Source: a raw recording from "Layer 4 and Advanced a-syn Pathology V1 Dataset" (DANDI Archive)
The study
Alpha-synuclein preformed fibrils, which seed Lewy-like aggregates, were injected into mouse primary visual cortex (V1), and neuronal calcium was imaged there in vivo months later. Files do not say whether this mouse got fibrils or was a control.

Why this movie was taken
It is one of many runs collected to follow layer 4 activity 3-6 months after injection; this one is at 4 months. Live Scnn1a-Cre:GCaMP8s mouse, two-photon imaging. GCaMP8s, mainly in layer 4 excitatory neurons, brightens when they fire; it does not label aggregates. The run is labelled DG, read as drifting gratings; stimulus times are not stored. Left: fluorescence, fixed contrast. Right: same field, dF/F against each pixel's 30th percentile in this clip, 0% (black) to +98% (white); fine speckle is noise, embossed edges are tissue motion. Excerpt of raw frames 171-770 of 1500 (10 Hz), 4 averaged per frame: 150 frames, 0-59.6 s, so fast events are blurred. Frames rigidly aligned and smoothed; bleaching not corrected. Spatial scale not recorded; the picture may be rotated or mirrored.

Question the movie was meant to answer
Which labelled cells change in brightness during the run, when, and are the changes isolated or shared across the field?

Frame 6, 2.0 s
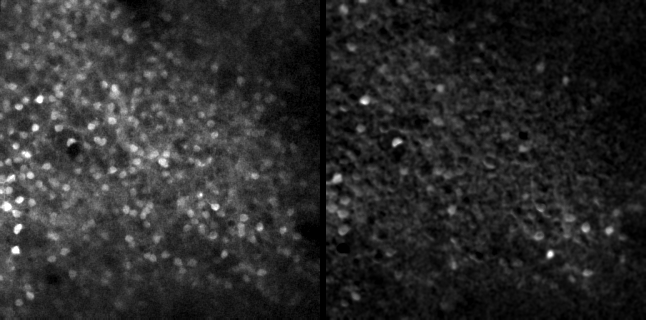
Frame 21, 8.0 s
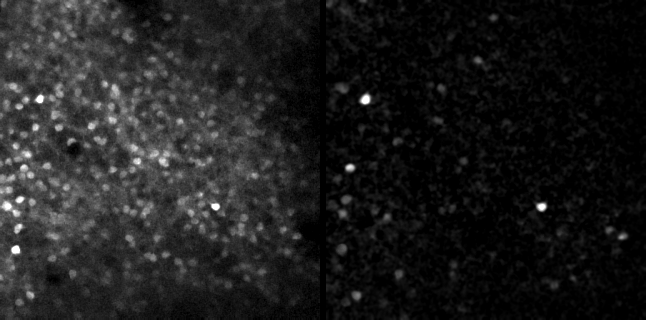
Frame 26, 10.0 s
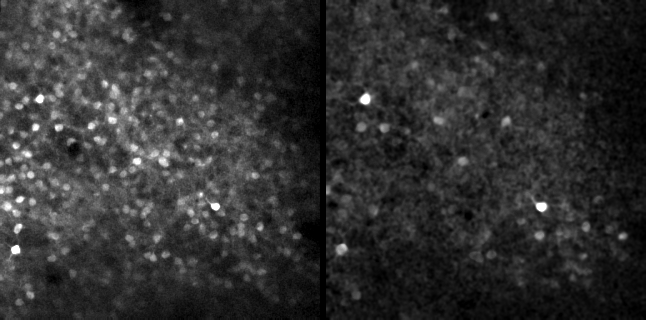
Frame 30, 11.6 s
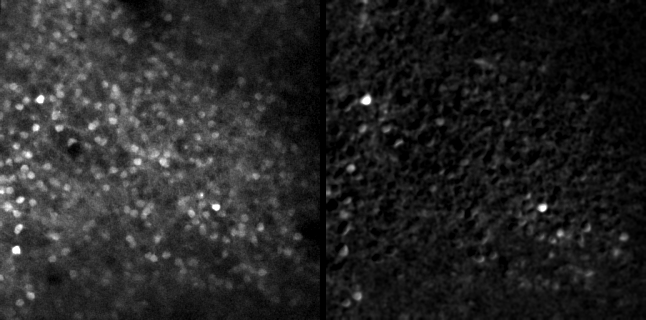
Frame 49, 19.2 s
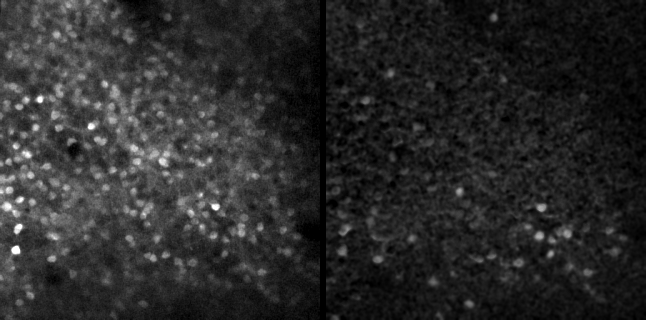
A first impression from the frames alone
Several dark 'holes' are neurons that are strongly active at other times. The notes mostly read dark holes as a focal slip. In the close-ups, two holes at 10.0 s appear to match a soma active at 22.0-23.6 s and the mid-field soma active at 34.0-42.8 s. Holes at 50.4 s match the deep cell, which was active until about 39 s, its bright neighbour of 36.4-37.2 s, and a weaker nearby soma. The deep cell's place is again dark at 54.4 s. Some holes may therefore report neurons quieter than their own baseline, set high by long activity, or somata left out of the raised haze. This would make slow turnover of the active population visible as both bright and dark cells. The matching is by eye.

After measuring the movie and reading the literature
Dark holes: mostly quiet cells in brightening surroundings
About half of the dark spots in the activity picture sit on real nerve cells, often cells that stay flat while the tissue around them brightens, and their apparent link with cells active at other times disappears when a lower baseline is used.

What cannot be tested comes first: there are no stimulus times, no axial reference and no fibril status, so cause is inferred and nothing here bears on pathology.

The first reader placed the holes correctly. In the main movie 294 of 565 local dips lie within 3 px of a soma centre, four times chance; the other half do not. The two mid-field holes at 10.0 s fall on cells that brighten later, and the deep hole at 50.4 s on the cell active until about 39 s. A third dark soma was never clearly active, and 60% of the 94 holed cells missed our activity criterion.

What they mean is more ordinary than proposed. The haze of processes rises and falls about every 4 s, perhaps with the gratings. A bright cell that does not join in looks dark on the grey field. The two mid-field cells changed by +1% and 0% while their rings rose 20% and 15%. This class is the largest, 128 of 294 events, and 88 of 147 before frame 131. Soma contrast is the first or second predictor of hole count in five of five usable movies. Simple dilution does not give the full depth, however.

The deep cell shows the reader's second mechanism. Long activity raised its 30th percentile 29% above its 5th; its hole is -26% by one and -4% by the other. At most 88 of 294 events fit this. Another 78 are below both baselines; 56 of those come in frames 131-150, where image correlation is lowest.

Do holes prefer cells active at other times? With the display's baseline, yes, in five of five movies, even when activity is scored from fast rises alone. With a 10th-percentile baseline, none of five shows a significant excess. A rolling baseline leaves small excesses in two. So the link, though not the holes themselves, depends on the baseline: 213 of 252 deep deficits survive lowering it. It does not independently show turnover; the bright phases already do.

Motion is a serious partial rival. Hole counts follow image correlation more closely than haze (0.71 against 0.49), and only 29 of 294 events lie in the better-correlated half of frames. Firing also lowers correlation, so the shares cannot be separated.

Processing matters throughout: the panel divides by a within-clip 30th percentile and clips at zero, the deep cell is clipped when bright, four-frame averaging blurs fast events, and a 60 s excerpt defines 'usual' brightness from the clip alone. Recomputing from the fluorescence panel removed the zero clipping, not the others.

Grating-driven neuropil more reliable than somata is published (PMC5519560), as are sliding low baselines. What remains is a caution for reading such panels.

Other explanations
Tissue motion or focal slip: as main cause about 20%, as a contributor likely. For: hole count tracks loss of image correlation (rho -0.80; partial 0.71 with haze held, larger than haze's own 0.49 with correlation held); partial 0.42 with lateral shift; half the events, and 56 of the 78 below both baselines, are in frames 131-150; only 29 of 294 are in the better-correlated half of frames. Against: correlation also drops when cells fire; named holes are single whole somata; 3 of the 4 holed cells examined were bright elsewhere. Axial motion cannot be tested.
Slow axial drift or bleaching: contributor. Ring baseline falls 8.5%, quiet somata 9%; slow non-soma components explain 54% of slow change in quiet and 63% in active somata. It does not account for the deep cell's fall from clipped ~837 to ~400, but does account for its ending somewhat below its 459-507 start.
True suppression below rest: about 5%. For: 78 events below both baselines, 22 of them (12 cells) before frame 131. Against: the deep cell is only 3-4% below its 5th percentile; dimming and motion overlap most of the rest.
Noise: probable for the half of dips off somata and for rec_16238897.avi; not for the enriched on-soma half.

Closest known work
PMC5519560 (opened), nearest: drifting gratings drive neuropil in mouse V1 more strongly and reliably than nearby somata, and its leak into somata is subtracted (factor typically 0.6). Same: raised haze around less responsive somata. Differs: layer 2/3, OGB/GCaMP6s, no dark holes discussed in the passages read. Left as new: only the caution that a 30th-percentile panel ties dark somata to active cells.
PMC5955878 (opened): baseline as the bottom 10% within +/-20 s; same remedy, epileptic mice.
PMC8643497 (opened): fibril-seeded mice, layer 2/3 of S1, neuropil-corrected, sliding 8th percentile; no holes in passages read.
PMC5823956 (FISSA; abstract only): neuropil contaminates soma traces.
PMC7318612 (abstract only): axial-motion correction uses a reference volume, absent here.

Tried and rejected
First matched test, on detected dips in frames 1-130: no significant active excess (p 0.34); all frames p 0.027, frames 131-150 p 0.14. The soma-trace version is significant with the 30th percentile, so the result depends on the detector. Baseline elevation predicts hole count strongly in the main movie (t 5.5), moderately in rec_16239013.avi (2.9), not in three others (0.4-1.5). On the whole-image dip map a 5th-percentile baseline gave MORE dips (1289 vs 565). Checks failed and 17 printed nothing. Non-soma components as an axial proxy may contain activity and settle nothing. A haze rhythm of about 4 s (autocorrelation 0.32) suggests gratings; inferred only.

